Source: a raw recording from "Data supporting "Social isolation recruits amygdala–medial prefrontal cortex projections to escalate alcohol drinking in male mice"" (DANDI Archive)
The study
The authors ask how social isolation and the projection from basolateral amygdala (BLA) to medial prefrontal cortex affect alcohol drinking and neural responses to alcohol and social contact in male mice. They use head-mounted miniscopes in drinking and resident-intruder tasks, with optogenetic stimulation of BLA terminals on some days.

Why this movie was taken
It is one of a set of resident-intruder recordings made before and after 14 days of isolation, with and without stimulation, to allow comparison. Here, male C57BL/6J mouse M2-3, after isolation, is freely moving in its home cage with an unfamiliar juvenile, added roughly 30 s before the clip; no stimulation that day. One-photon imaging of prelimbic cortex through a GRIN lens; GCaMP7f brightens when a neuron is active. BLA carries Chrimson, unused here. Left: background-filtered fluorescence. Right: each pixel minus its 25th percentile in this clip (a difference, not dF/F). 200 frames, 0-59.7 s, about 0.3 s apart, each averaging 3 raw frames. No motion or bleaching correction by the clip makers; scale, behaviour and contact times not given; orientation may be rotated or mirrored. The excerpt was not chosen for its content and may be uneventful.

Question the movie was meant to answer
Does prelimbic activity change over this minute with a juvenile present, and if so, where and when?

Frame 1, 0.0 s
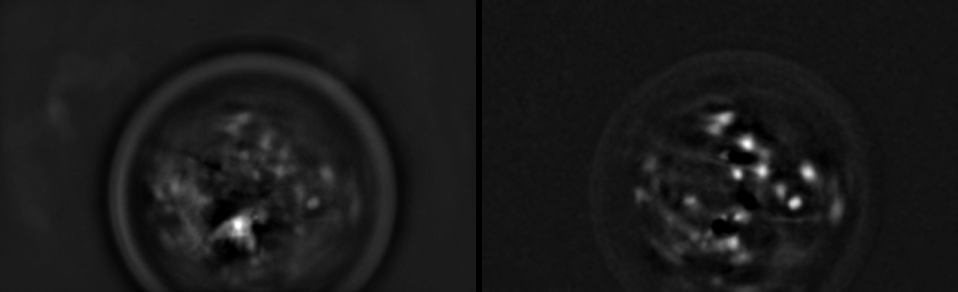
Through the GRIN lens we are looking at prelimbic neurons, probably mostly pyramidal cells, in a mouse isolated for 14 days and now sharing its cage with an unfamiliar juvenile. When these cells fire, calcium enters through voltage-gated channels and binds GCaMP7f, so brightness follows recent spiking, smeared over several hundred milliseconds or more. Prelimbic cortex combines input from thalamus, hippocampus, other cortex and BLA, whose glutamatergic axons excite pyramidal cells and also recruit local interneurons that restrain them (shown in slices, PMC4804386). In other work, some prelimbic neurons rise and others fall at the start of social interaction (PMC11424234). Here the BLA terminals are not driven by light, so the clip samples activity during the encounter itself, after the juvenile's first half minute.

The network already appears active in a sparse, scattered way: roughly a dozen compact, soma-like spots stand above their own low level, clustered in the upper-central and one lateral part of the field, while most of the tissue between stays near baseline. Their neighbours' silence suggests selective firing rather than a uniform rise. Each site is compared with its own lower-quartile level, so a dark soma-sized patch is probably a neuron that is silent now but active for much of the minute; it need not mean the tissue has moved. The faint thin lines could be vessels or dendrites. One frame cannot link any of this to contact.

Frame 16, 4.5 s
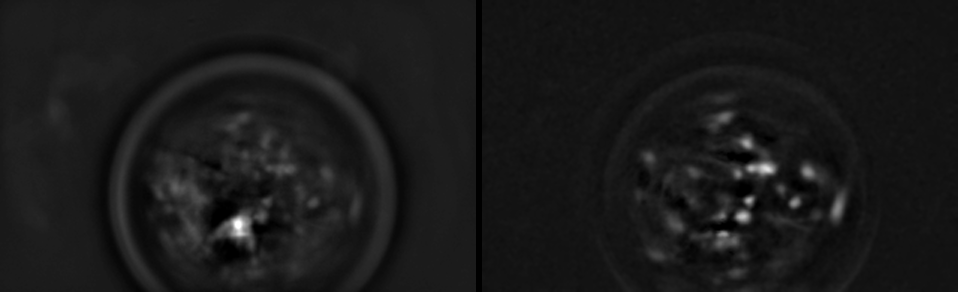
The active ensemble is turning over: some prelimbic neurons quiet down while close neighbours become active. The brightest upper cell, the pair above it and several lateral cells dim steadily from about 1 s or earlier without changing position. They all lose signal at much the same pace, about 35-45% over 4.5 s. That is slower than GCaMP7f's own decay after a few spikes (half-decay about 0.3 s in fly neurons, PMC10060165). Firing may be tapering off in each cell, but the common pace also fits slow calcium clearance from strongly filled somata, so the decline alone does not report spike rate. Meanwhile a central cluster broadens as an adjacent cell joins it by 2.4 s, a cell below brightens over the same period, and a small cell between them emerges from about 2.4-3.0 s and is clear by 4.5 s.

Opposite changes in neighbours argue against bleaching or a uniform brightness change. They would fit shifting excitatory input, perhaps with local inhibition, though neither is visible here. The lens rim shifts slightly, but the tissue moves by far less than a soma's width, so the elongated signal near the far edge is probably also a neuron, out of focus. Without contact times, the turnover cannot be tied to the juvenile.

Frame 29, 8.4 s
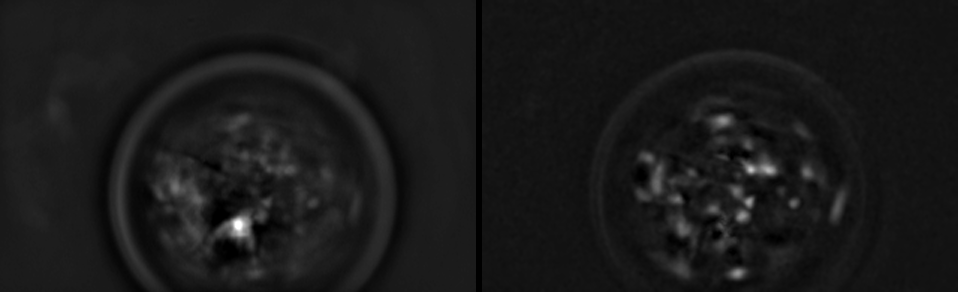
The active ensemble keeps turning over, with each prelimbic neuron following its own time course. The small central cell that emerged earlier brightens further, peaks around 5.7-6.6 s, and is fading by 8.4 s. The larger cell just below it dims more gradually, as do the cell above the central cluster and a small round lateral cell. The two-lobed central cluster stays bright until about 7.8 s, which probably requires continued firing, since it neither rises nor falls much for three seconds.

Activity also builds on the opposite side of the field: a cell group appears by 5.7 s and is clear by 6.6 s, while a cell near the lower edge brightens through 7.2 s. These staggered changes suggest that different inputs reach different cells, rather than a common arousal signal, though contact times are unknown.

From about 7.8 s a new set starts up almost together: a previously dark central cell is already bright at 8.4 s, and two upper central cells and one on the near side begin to climb. The lens rim shifts at the same time, but the tissue itself hardly moves, so this late recruitment is probably real calcium entry.

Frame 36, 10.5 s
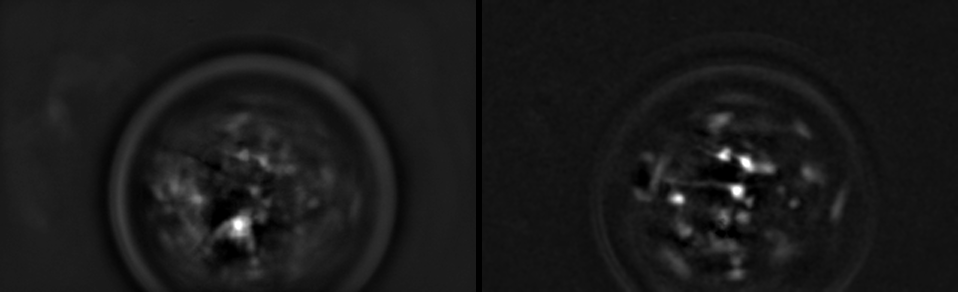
A small set of prelimbic neurons is strengthening together while others nearby quiet down, so signal is becoming concentrated in fewer, brighter cells. A central cell, already climbing at 8.4 s, more than doubles and peaks by about 10.2 s; a cell above it emerges over the same period, and a lateral cell keeps rising through 10.5 s. The brightest upper spot sits just beside the two-lobed cluster, so it is probably a third neuron joining while the outer lobe dims. The small cells just below the central one also fade, as does the cell near the lower edge.

A rise over one to two seconds probably reflects repeated spiking, with calcium entering faster than it is cleared. Shared excitatory input could recruit these scattered cells, and local inhibition could quiet the others, but neither is visible.

A thin line reaching the central cell brightens with it, starting at the same time near 7.8 s and peaking at the same 10.2 s, while the tissue hardly moves. It is therefore probably that neuron's calcium-filled dendrite, lying along the imaging plane, rather than a shifted vessel border. The dark bands beside the brightest cells are partly a surround left by the background filter.

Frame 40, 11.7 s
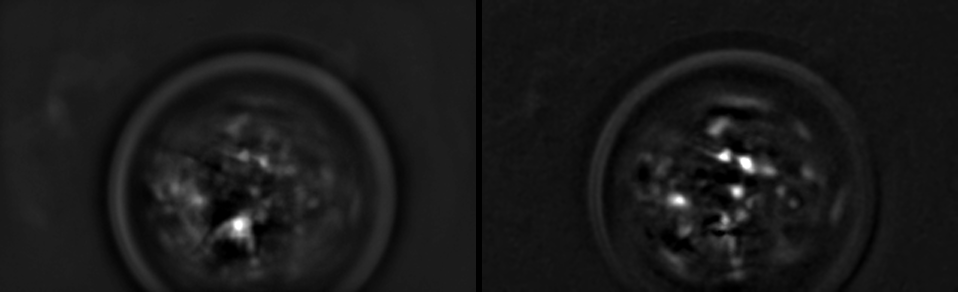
The bright ensemble is mostly holding: the inner and outer upper central cells and the lateral cell stay bright or rise slightly, while an upper cell and a neighbour of the lateral cell strengthen more. Holding near peak for more than a second suggests that these neurons keep spiking, so that calcium entry roughly matches clearance by pumps and buffers. The central cell that rose earlier is instead easing down smoothly from 10.5 s, so its firing is probably falling off.

The thin line reaching that cell fades faster than the cell does, losing about half its signal by 11.4-11.7 s while the soma keeps most of its own. A dendrite would behave this way, because a thin process clears calcium sooner than a soma; in cortical layer 5 cells, somatic calcium signals also rise and decay more slowly than dendritic ones (PMC6974354).

At 11.7 s the lens rim shifts abruptly and dark bands open in the lower field. The tissue moves by less than a tenth of a soma's width, so this can affect faint structure near steep edges, but it does not explain the smooth changes in the bright cells or the line.

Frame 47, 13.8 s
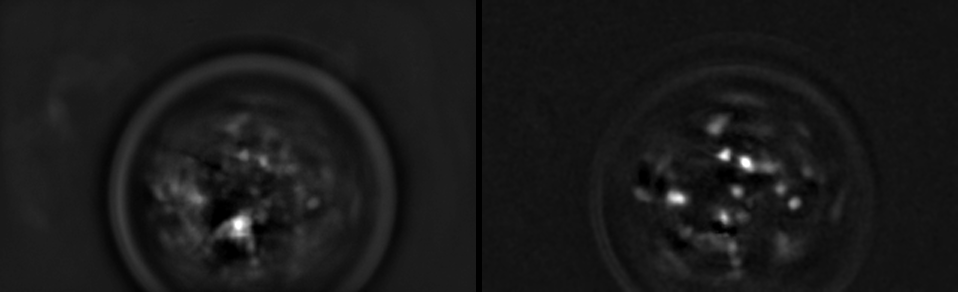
One prelimbic neuron is recruited again while much of the existing ensemble holds. The small round cell on the side opposite the bright lateral cell was active when the clip began and had faded to about a third; it is faint through 12.6 s, starts brightening by about 13.2 s and stands out by 13.8 s, still rising. Such an onset fits a run of spikes with rapid calcium entry, and its return shows that a cell which drops out of the ensemble can rejoin it. A neighbour beside it brightens modestly and slightly earlier, from about 12 s, so shared input to both cells is possible, though their timing differs.

The central cell keeps easing down, which fits an end to its firing followed by slow clearance. The lateral cell stays bright, and the two upper central cells remain strong, though the outer one weakens slightly, suggesting that their spiking continues. A short tapering line on the outer one is probably the start of a dendrite.

The rim returns toward its usual position and dark bands in the lower field shrink, so the apparent recovery of faint lower structure is uncertain. The recruited cell brightens in place, so movement is a poor explanation.

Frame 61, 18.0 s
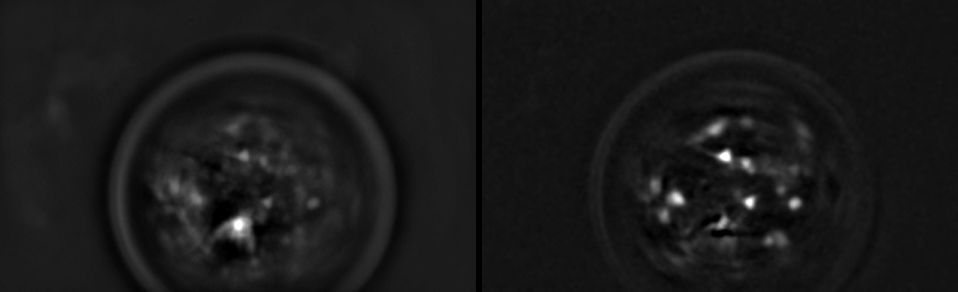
Activity shifts between neighbouring prelimbic neurons. In the upper central pair, the inner cell dims from about 15.3 s, while the outer cell dips until then and brightens again through 17.4 s. This opposite change supports two separately driven neurons. Lower down, the central cell continues its long fade as an adjacent cell emerges by 15.3-15.9 s and becomes bright by 17.4-18.0 s. Both are visible at separate positions midway. The riser sits exactly where the small cell that peaked at 6 s was, so this is probably that neuron recruited again. Its two-second climb fits sustained or repeated spiking. Changing excitatory input could produce both exchanges, with or without local inhibition.

The recently recruited round cell peaks around 15.3 s and then eases down, so its rise lasted about two seconds, longer than a single brief burst. The lateral cell remains active.

A lower cell pair and two spots flanking the lateral cell also brighten from about 16-17 s. Their changes are many times larger than tissue movement could cause, so they are probably neurons joining the ensemble as well.

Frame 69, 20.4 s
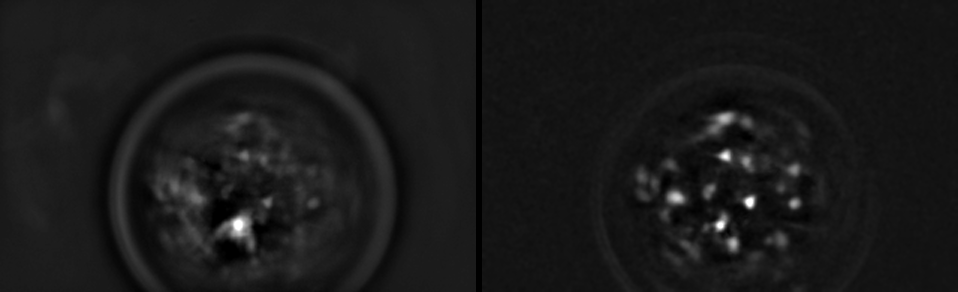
The active prelimbic ensemble is broadening: established neurons stay active while several quieter ones join. The strongest newcomer is the uppermost cell, which more than triples from 18.0 to 20.4 s, and a cell near the bright lower structure also more than doubles. The re-recruited central cell holds its brightness through 20.4 s, supporting sustained spiking rather than one brief burst. A small cell between it and the lateral cell appears faintly at 18.9 s and strengthens to 20.4 s, while another on the far side, near the round cell, brightens again by about 19.2 s. Such gradual rises fit calcium accumulating over repeated spikes, probably from different inputs to each cell.

Other cells weaken: the outer upper central cell eases down, the small cell below the lateral cell fades, and the lateral cell dips until about 19.5 s, then partly recovers. These mixed changes argue against a field-wide arousal signal.

The resting-bright lower structure jumps within about a second as the rim shifts near 20 s, faster than the neurons around it. It is probably largely displacement or focus over a very steep edge. The lower pair dims but stays visible.

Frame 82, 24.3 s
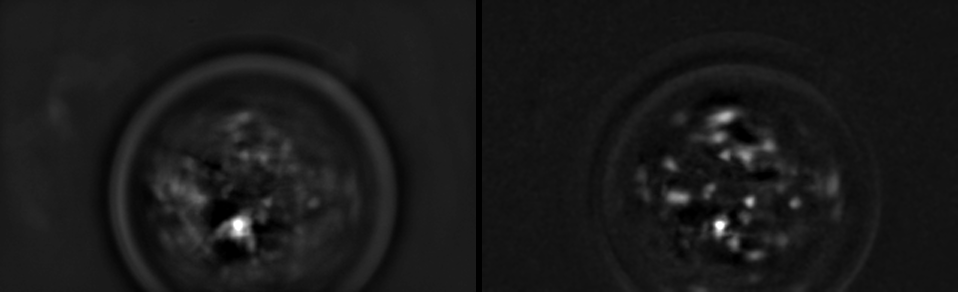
The active ensemble is exchanging members rather than shrinking: about as many sites are bright at 24.3 s as at 20.4 s, but several long-active prelimbic neurons wind down while others take their place. The re-recruited central cell stays bright to about 21.3 s, then dims steadily without moving. The outer upper central cell loses half its signal over the interval; its inner neighbour's original site dims by about a third, although signal just beside it holds, so an overlapping cell may contribute. All these declines take seconds, so firing has probably slowed or stopped, but slow clearance sets much of their pace.

The lateral cell and a smaller cell above it behave differently: both brighten until about 21.6-22.2 s, then ease down. The lateral signal also widens, because an adjacent neuron brightens beside it and peaks near 22 s. The uppermost cell peaks at about 21.6 s.

New spots beside the upper pair, near the lower edge and along the far margin climb over two to three seconds. They appear near dark bands, but the tissue moves too little to create them, so they are probably recruited neurons. The resting-bright lower structure strengthens too and is less trustworthy.

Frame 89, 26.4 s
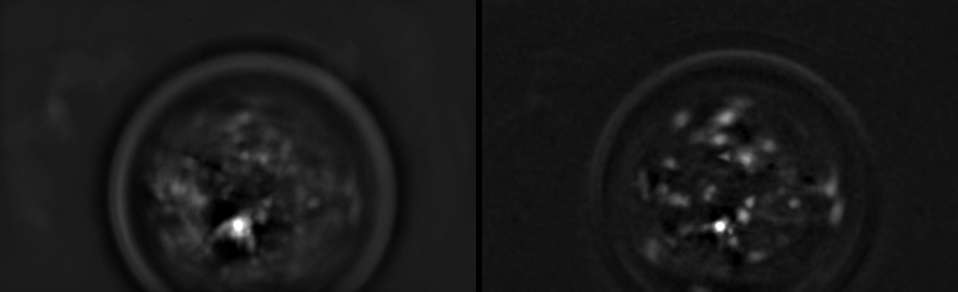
The prelimbic ensemble now thins: about 14 sites are bright at 24.3 s and only 8 at 26.4 s, as many cells recruited after 18 s fade together and few replace them. One close pair trades places. The central cell active since about 17 s keeps dimming, while the cell just below it, already rising at 24.3 s, matches it by 25.8-26.1 s and is brighter at 26.4 s. These two sit where the small cell and the larger cell below it were active in the first eight seconds, so the same pair is probably being used again. Both stay in place and remain separate, so displacement is a poor explanation. The newcomer's gradual climb fits repeated spiking and accumulating calcium. The other cell had been fading for several seconds beforehand, so the two changes need not be linked by inhibition.

The lateral cell and the smaller one above it continue to fade. A diffuse patch near the lower margin on that side appears by 25.8 s and persists as the rim shifts either way, so it may be an out-of-focus neuron becoming active. The streak beside the resting-bright lower structure appears only with the 26.4 s shift and is probably displacement.

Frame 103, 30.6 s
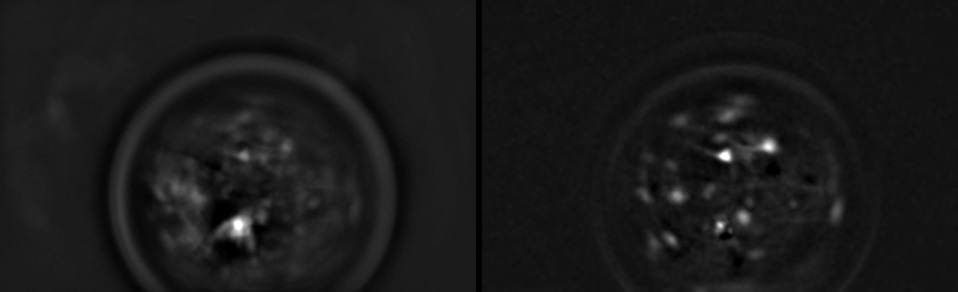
Activity is concentrating in two strongly driven prelimbic neurons while little else is bright. The compact inner cell, the same neuron that was strong at 10-20 s, climbs again from about 27.3 s and stays bright, while the outer one follows from about 28.2 s and is still rising at 30.6 s. These staggered climbs of two seconds or so fit repeated spiking that loads calcium faster than it is cleared. The middle cell between them fades slowly to 30.0 s and then drops by about half within 0.6 s. Selective excitation, with or without local inhibition, could produce the slow exchange.

The last drop of the middle cell is faster than calcium falls in these neurons and coincides with the abrupt weakening of the resting-bright lower structure as the rim swings back, so it is probably a displacement or focus effect. The two bright cells stay bright through it, so their recruitment is probably real. Thin tapering lines reach them and run roughly the same way as the line seen on the central cell at 10 s, so they are probably dendrites, though vessel edges are not excluded.

In the earlier exchange, the newcomer stays active as its neighbour nearly disappears. The lateral cell brightens again from about 28.5 s.

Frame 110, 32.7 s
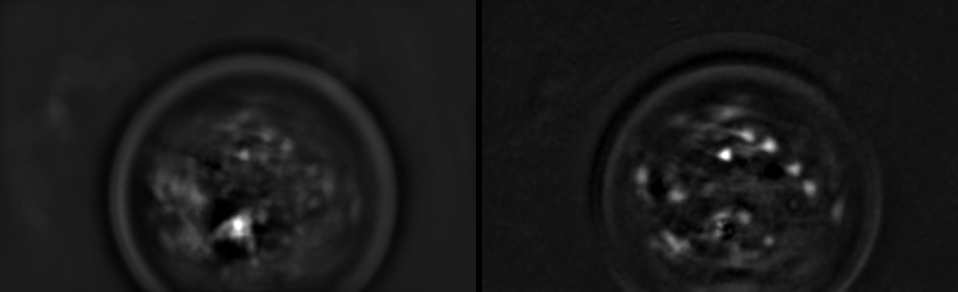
The active ensemble broadens again, from about 7 to 11 bright sites, as several quieter prelimbic neurons join the two strongly driven ones. On the far side, a cell just beyond the outer bright neuron appears faintly by about 30.9 s, followed by its neighbour nearer the margin; both are clear by 31.8 s and keep brightening to 32.7 s. A small lower cell emerges by 31.8 s and levels off, while an elongated cell above the bright pair climbs throughout. From about 31.8 s two overlapping cells near the lower margin also begin to rise. The tissue moves far too little to produce these changes. Climbs of one to two seconds fit repeated spiking. The onsets fall close together, which shared excitatory input could explain, but with this many cells starting at scattered times such a cluster can also occur by chance.

The inner bright neuron holds, probably through continued firing, while the outer one stops rising at about 31.5 s and dims slightly. The winner of the earlier exchange also fades slowly.

A cell at the opposite margin brightens next to a dark, soma-sized site, which is probably a neighbouring neuron in its quiet state. The fragmented lower spot at 32.7 s coincides with another rim shift and is probably displacement.

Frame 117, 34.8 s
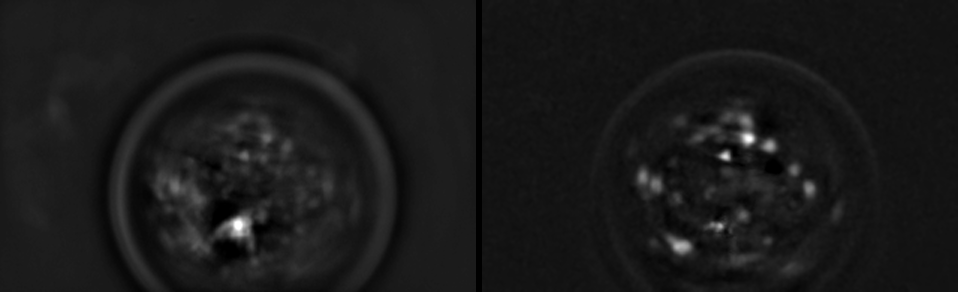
The active ensemble is shifting again: one strongly driven prelimbic neuron winds down as three other sites strengthen. The compact inner neuron holds until about 33.6 s, then dims, probably as its spiking slows. The elongated cell just above it continues the climb begun near 31 s, pauses at about 33.6-34.2 s, then brightens again and is the brightest by 34.8 s as a second source at its lower end joins in. A neighbour beyond it appears from about 33.3-33.6 s. Near the lower margin, a streaky patch that was already rising builds into a compact, soma-like spot. These rises of one to several seconds fit repeated spiking and continue through rim shifts in both directions, so displacement alone is a poor explanation.

At the near margin, a dark patch persists to about 33.6 s, then gives way to a cell that emerges by 34.2 s and is clear by 34.8 s. It lies where the near-margin cell was active at 6-8 s and at 18 s. The patch was therefore probably that neuron at rest, since its baseline here already includes some of its active time.

The outer neuron and the recently recruited far-side pair dim slightly, so their drive is probably easing.

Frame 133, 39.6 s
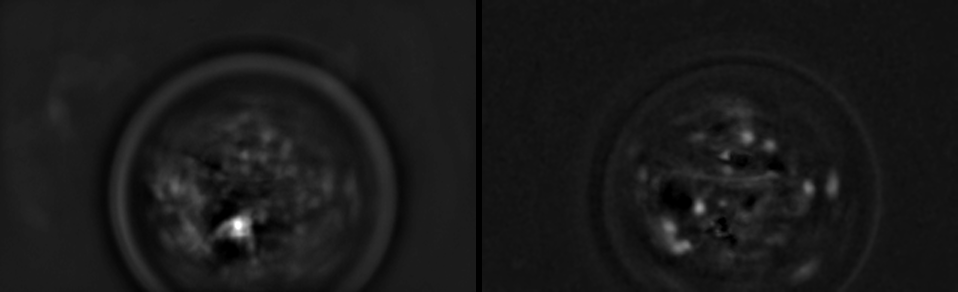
The prelimbic ensemble thins, from about 13 to 9 bright sites, as its upper and near-margin parts wind down and activity moves to fewer, other cells. The elongated upper cell peaks by about 35.4 s, then fades steadily; the inner neuron also dims, and the near-margin pair has lost more than half its signal by 39.6 s. These declines last several seconds, as they do throughout this field, so firing has probably slowed or stopped, with clearance setting much of the pace. The long-active lateral cell has also fallen to its floor, and its site now appears as the dark patch beside the new compact cell.

Just below the inner neuron, a cell brightens within about a second, by 35.7 s, and fades after 36.3 s, which fits a short burst. On the far side, a neuron nearer the lens edge emerges by 36.3 s and stays active. Toward the lower near side, a neighbour joins the lower-margin spot from about 37 s and a compact cell appears from about 38.4 s; both strengthen in place, so their recruitment is probably real.

From about 39 s a thin line and a soma at its far end begin to brighten together. Their shared onset suggests a dendrite filling with calcium, rather than a vessel edge revealed by the rim shift.

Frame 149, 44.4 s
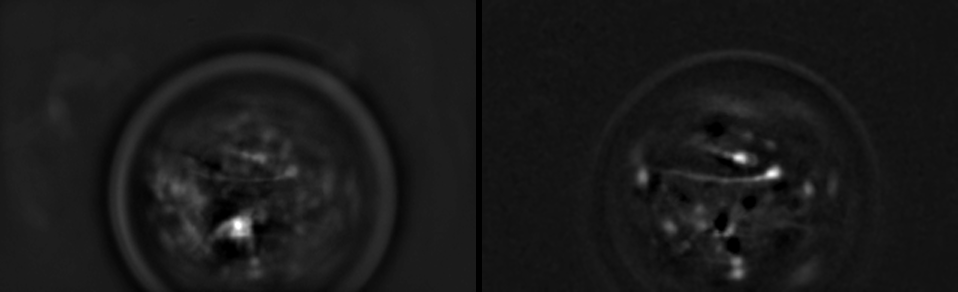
Two prelimbic neurons become strongly active in turn while the near-side lower cells wind down. The outer neuron, already rising at 39.6 s, climbs steadily and peaks near 44 s; the inner one emerges by about 43 s and outshines most others at 44.4 s. Climbs of this kind fit repeated spiking. Neither is one of the pair that dominated near 30 s: both sit at clearly different places.

A long, thin process leading into the outer neuron brightens along with its soma, smoothly and through rim shifts in both directions. It is therefore probably a calcium-filled dendrite. In medial prefrontal cortex, apical dendrites run toward the midline, so one can lie along the imaging plane. Process and soma start within one frame of each other and peak together, as expected if back-propagating spikes load the dendrite. In cortical layer 5 cells, somatic and dendritic calcium signals are strongly coupled in this way (PMC6974354), but at this frame rate synaptic drive cannot be excluded. The inner neuron also shows a short tapering process.

A pair of cells at the lower edge brightens from about 41-42 s and a near-margin cell from about 43 s, while the upper and far-side cells fade, so drive remains selective.

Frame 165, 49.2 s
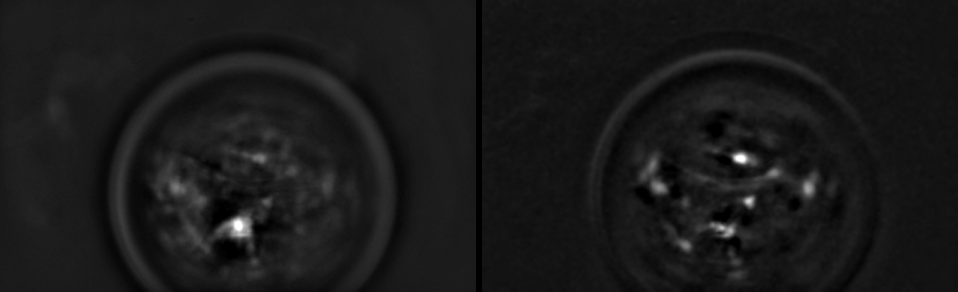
The two strongly driven prelimbic neurons now separate. The outer one dims gradually from 44.4 to 49.2 s, probably as its spiking slows, and its long process fades with it, supporting the dendrite reading. The process fades sooner than the soma, as expected if thin dendrites clear calcium faster. Its doubled look at 46.8 and 49.2 s is too wide a split for the small tissue movement, so a second faint process may run alongside. The inner neuron dips until about 46.5 s, then brightens sharply by 47.7 s and stays strong; its short process dips and recovers in step, which fits a renewed bout of firing.

Activity also spreads through the near side. Two cells appear by 45.9 s; one strengthens while the other fades, and a lower cell joins by 47.7 s. A central neuron shows a larger swing: its site is dark until 45.9 s, then brightens through 49.2 s. It is the same neuron that was active around 6 s and from 16 to 26 s, so the dark site was probably its resting state and this is a third bout. On the far side, a cell active since about 32 s strengthens, while the lower-edge pair fades. The resting-bright structure fragments with the shifts and is less trustworthy.

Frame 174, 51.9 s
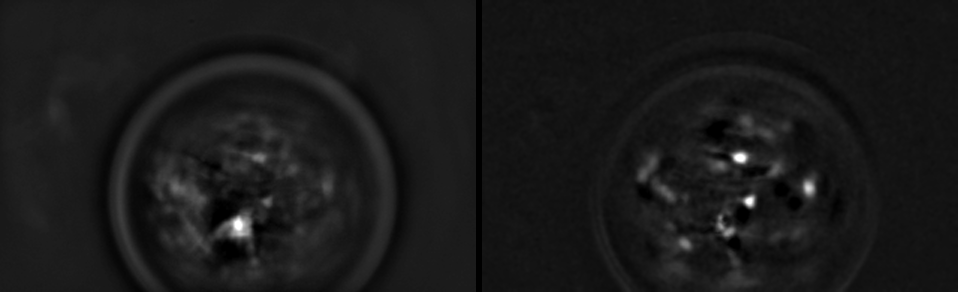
A few prelimbic neurons carry most of the activity, and the number of bright sites stays low, about seven or eight. The central neuron, in its third bout, and the far-side cell are still climbing, which fits continued spiking; the inner neuron stays near its brightest. The outer neuron holds until about 50.1 s, then dims to 51.6 s, and its long process is nearly lost by 50.4 s. That process had been fading for seconds before the rim shift at 50 s, so falling calcium explains the loss better than displacement and supports the dendrite reading.

On the near side, the round cell fades from about 49.5 s, while the lower cell persists. New signals appear beside the inner neuron by 50.1 s and, from about 51.3 s, in two cells above it and in one on the near side, so recruitment is beginning again as the interval ends. Two dark sites close to the central neuron and on the far side lie where the cell below it and the small round cell were active earlier, so they are probably those neurons at rest. The resting-bright structure's ring-like breakup is probably displacement.

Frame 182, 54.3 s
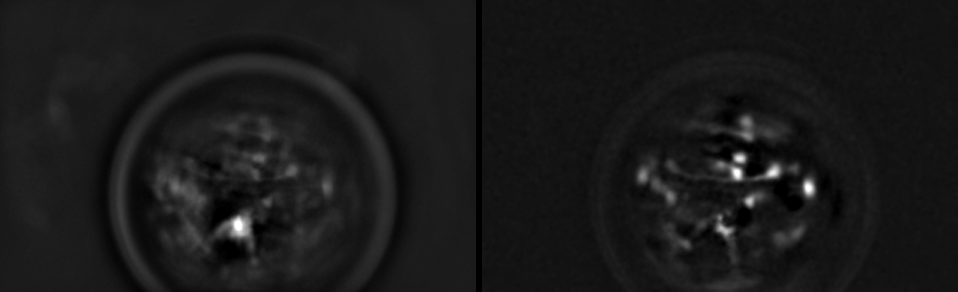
The prelimbic ensemble broadens quickly after its long quiet stretch: bright sites go from about 7 to 11 as roughly a dozen cells above, beside and around the central group rise within two seconds. Within this, activity passes from the inner neuron to its close neighbour while the outer neuron re-engages. The neighbour, just below the inner cell, emerges by 52.2-52.8 s and is brighter than it by 54.3 s; it lies where a small cell was active when the clip began. The inner cell dims in place, so its firing is probably slowing while repeated spiking loads its neighbour with calcium.

The outer neuron reverses its long decline, and its thin process brightens with it along the same path as at 40-49 s, becoming visible progressively farther from the soma. Spikes travel along dendrites in milliseconds, so this lengthening over about a second probably reflects calcium accumulating to a visible level. The repeat supports the dendrite reading, although its path beneath the newly active cell leaves its ownership uncertain.

The central neuron and lower near-side cell fade, while the far-side cell rises further and holds. Most cells move up together but not all, so a shared input is possible without being shown: clusters of this size can arise by chance.

